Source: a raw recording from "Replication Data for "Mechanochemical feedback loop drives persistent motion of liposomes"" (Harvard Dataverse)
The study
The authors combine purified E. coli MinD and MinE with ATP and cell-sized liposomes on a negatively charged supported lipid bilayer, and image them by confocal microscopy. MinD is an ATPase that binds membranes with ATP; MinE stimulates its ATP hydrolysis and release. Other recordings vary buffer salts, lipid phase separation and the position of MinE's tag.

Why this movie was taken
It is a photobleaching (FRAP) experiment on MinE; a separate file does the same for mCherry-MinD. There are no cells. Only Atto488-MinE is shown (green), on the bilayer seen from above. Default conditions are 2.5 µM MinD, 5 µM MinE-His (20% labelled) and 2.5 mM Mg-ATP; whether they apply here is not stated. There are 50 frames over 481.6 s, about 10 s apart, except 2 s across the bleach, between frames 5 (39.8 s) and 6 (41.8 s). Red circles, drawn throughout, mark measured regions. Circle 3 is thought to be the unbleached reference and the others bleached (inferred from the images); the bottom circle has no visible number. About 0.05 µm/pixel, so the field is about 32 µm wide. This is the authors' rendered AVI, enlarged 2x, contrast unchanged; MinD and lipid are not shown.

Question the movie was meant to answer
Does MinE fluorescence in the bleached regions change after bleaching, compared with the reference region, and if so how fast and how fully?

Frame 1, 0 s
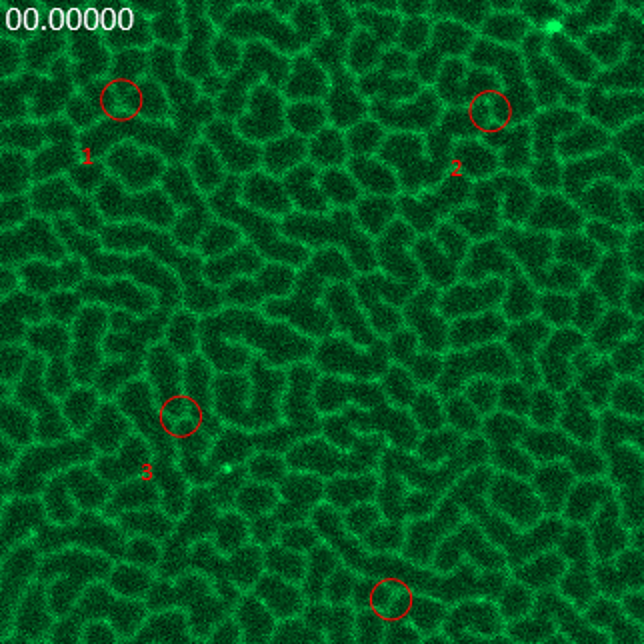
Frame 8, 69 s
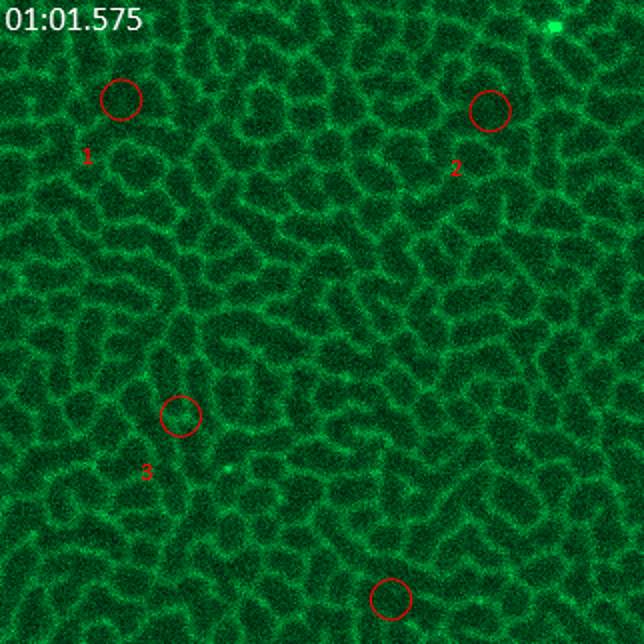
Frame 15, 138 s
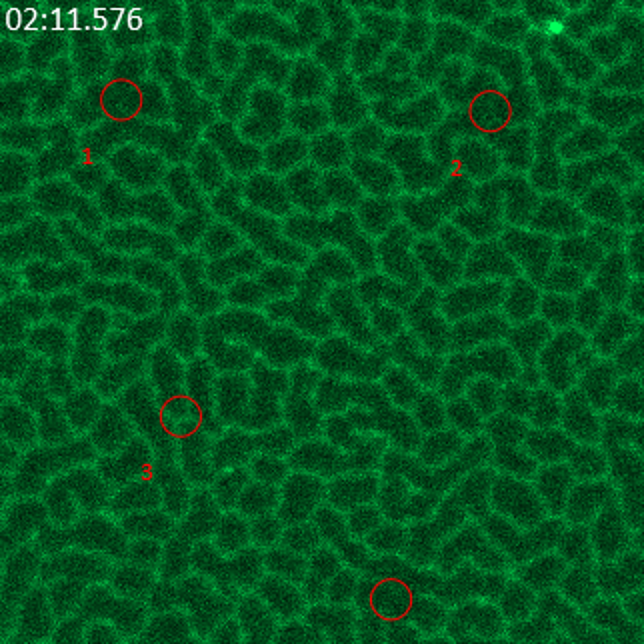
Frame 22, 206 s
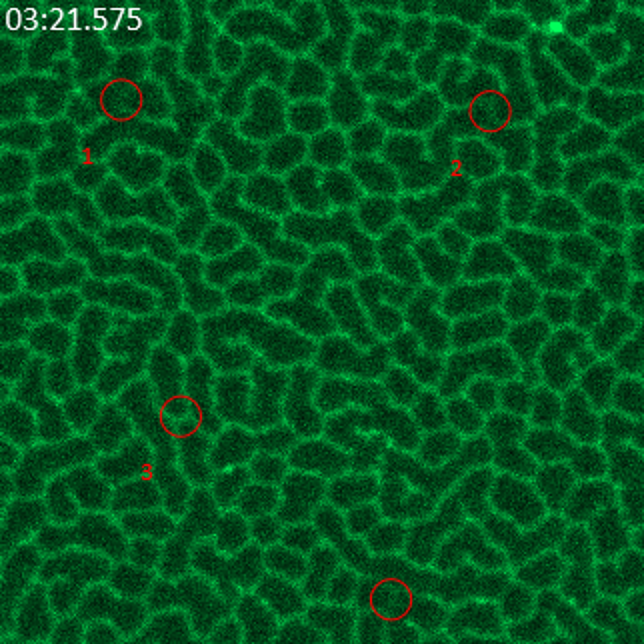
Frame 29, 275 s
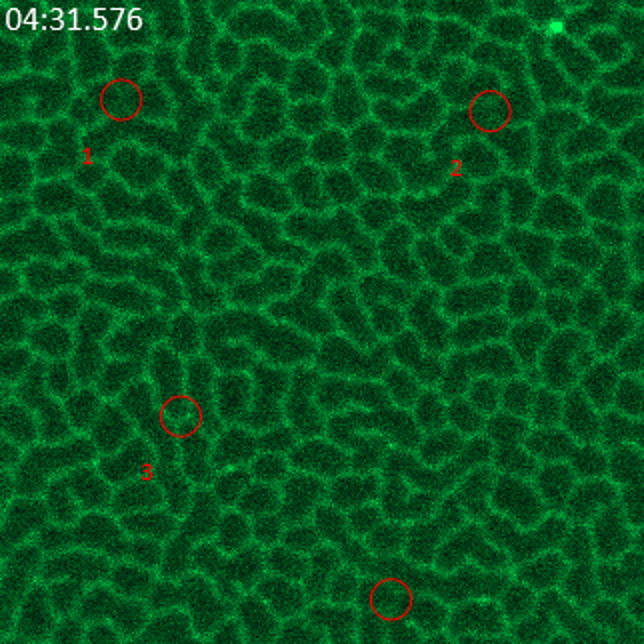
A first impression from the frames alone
The MinE mesh subdivides and closes up instead of coarsening. Seen (counts from the notes): enclosed MinE-poor patches rise from about 140 to about 180 and free strand ends fall by more than a third, while most strands stay in place. Example: an upright strand near circle 3 reaches the far side of a U-shaped patch and closes off a rounded one. Known: a foam or phase-separated pattern governed only by line tension loses domains over time as small ones shrink or merge. Inference: the mesh seems to approach a preferred patch size by splitting oversized patches, as a driven reaction-diffusion pattern could. The background does not explain which process extends a MinE strand across a patch. Caveat: focus alters how many thin strands are detected, so only sharp frames can be compared.

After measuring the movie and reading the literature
Loose ends of a protein mesh join up
In one cell-free film of two bacterial division proteins, 45 of 66 dangling MinE strands came to meet a neighbouring strand over eight minutes, while 2 of 66 retracted and the rest of the network stayed in place; the cause is untested.

First the gaps. There is one MinE movie; the only other movie is MinD for 30 s, so nothing is replicated. MinD in the same field, locked focus, ATP depletion and an unilluminated control are missing, so no cause is tested.

MinE forms a nearly fixed net of bright strands around dark patches, about 1.5 um apart. The net does become more closed. Focus drifts and is restored at frames 22 and 40, so I matched all frames in spectrum and noise. Complete patches rise from 117 to 155 and free ends fall from 71 to 27. The count also rises in unmatched frames while focus worsens. Tracking gives 47 extra splits and 3 mergers, against 2-10 splits and 1-8 mergers for interleaved frames.

Of 66 free ends, 45 joined another strand, 19 persisted and 2 retracted. Run backwards, 1 of 19 joined. Noise alone joins 5 of 63, 15 of 58 or 8 of 49 in early interleaved sets, chiefly at gaps under 0.3 um. At 0.3-0.5 um the contrast is clear: 17 of 19 against 1 of 18 and 2 of 12; at 0.5-0.8 um, 12 of 27 against 0 of 23 and 2 of 25. These are single-plane confocal frames without projection. Averaging three frames, the enlarged 8-bit AVI and the filter could blur or flicker the shortest gaps, but would not make a one-way trend.

Several results limit the claim. Closing sites brighten slowly and many began brighter than patch interiors; the number of shallow basins is unchanged at about 200. Much of the rise therefore completes divisions already partly present, which partly meets the first reader's own refutation test. The circle-3 example is genuine but bridges only in the last frames.

The inference that oversized patches split to reach a preferred size is not shown. Large patches do split more and size variation falls, and 6 of 29 new segments are far from any old end. But large patches are the lobed ones holding free ends; gap length, not patch area, separates ends that join. Spacing is constant, and 71 unsplit patches show no dependence of growth on area or sides. Two tiny patches filled in; the smallest sizes are too few to test.

The best reading is annealing of a quasi-stationary MinDE labyrinth. General strengthening of strands remains possible: raw strand level is flat between frames 1, 22 and 50, but bleaching could hide a rise.

Stationary MinDE labyrinths are known (PMC8155659). The counts of one-way strand-end closure are what is left as new. The source paper could not be opened, and remembered 'Turing foam' theory was not found.

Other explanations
1) Focus, noise or threshold artefact as the whole effect: about 5%. Rise survives spectral matching, worsening focus and six-frame averages; time reversal gives 1 of 19. It does explain part: up to about a quarter of ends flicker at short gaps.
2) Preferred patch size reached by splitting oversized patches: about 15%. See above. 6 of 29 new segments lie away from any old end, which would fit it.
3) Slow strengthening of MinE strands everywhere, so weak links cross threshold: about 15%. For: gradual brightening, many sites part-bridged at the start, basin count constant, highest contrast at f40. Against: raw strand level at fixed sites is 122.7, 122.6 and 124.3 at f1, f22, f50, with interiors 62.4, 60.6, 59.3, though photobleaching could mask a rise, and contrast at f40 (128.0 v 55.5) cannot be separated from focus.
4) Imaging- or bleach-driven change: about 5%, untested; gains occur in all quadrants.
5) Foam-like coarsening: disfavoured. Two small patches filled in; no area or side-number dependence, but small-patch bins hold 0-1 patches, so shrinkage of the smallest is hardly tested.

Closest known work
Nearest opened: PMC8155659: MinD with MinE-His on flat bilayers forms stationary labyrinths and spots at high MinD, which can coexist or switch with waves. Same proteins and class of pattern. Left as new: counts of free-end closure and the absence of retraction over minutes; the passages read do not follow these.
PMC8175580 (opened): lists quasi-stationary labyrinths, spots and mesh-like patterns, and calls wavelength selection an open problem; no strand closure in passages read.
PMC6922632 (opened): quasi-stationary patterns with minimal MinE constructs.
PMC7986748 (opened): MinDE reshapes membranes; not this mesh.
PMC5473585, PMC6158289 (opened): no match for the words searched. PMC6823393 (opened): matches concern FtsZ.
PMC4801307: not readable.
From memory, not opened: Glock et al. 2019 ACS Synth Biol on stationary MinDE patterns; theory by Weyer, Roth and Frey on effective interfacial tension, 'Turing foams' and interrupted coarsening, which may use Min mesh data and cover related behaviour (not found).

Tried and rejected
Focus as sole cause (matching; six-frame averages). Noise as sole cause (interleaved and time-reversed nulls); it remains a real contributor at gaps under 0.3 um. Shortening wavelength (none). Von Neumann law and drift of patches to a set size (none, small bins sparse). Patch area as predictor of which ends join (not supported). MinD movie as replicate (too short). Bright particles as an independent focus gauge: one saturates, the other's peak follows mesh contrast, so focus and strand strength could not be separated at f40.

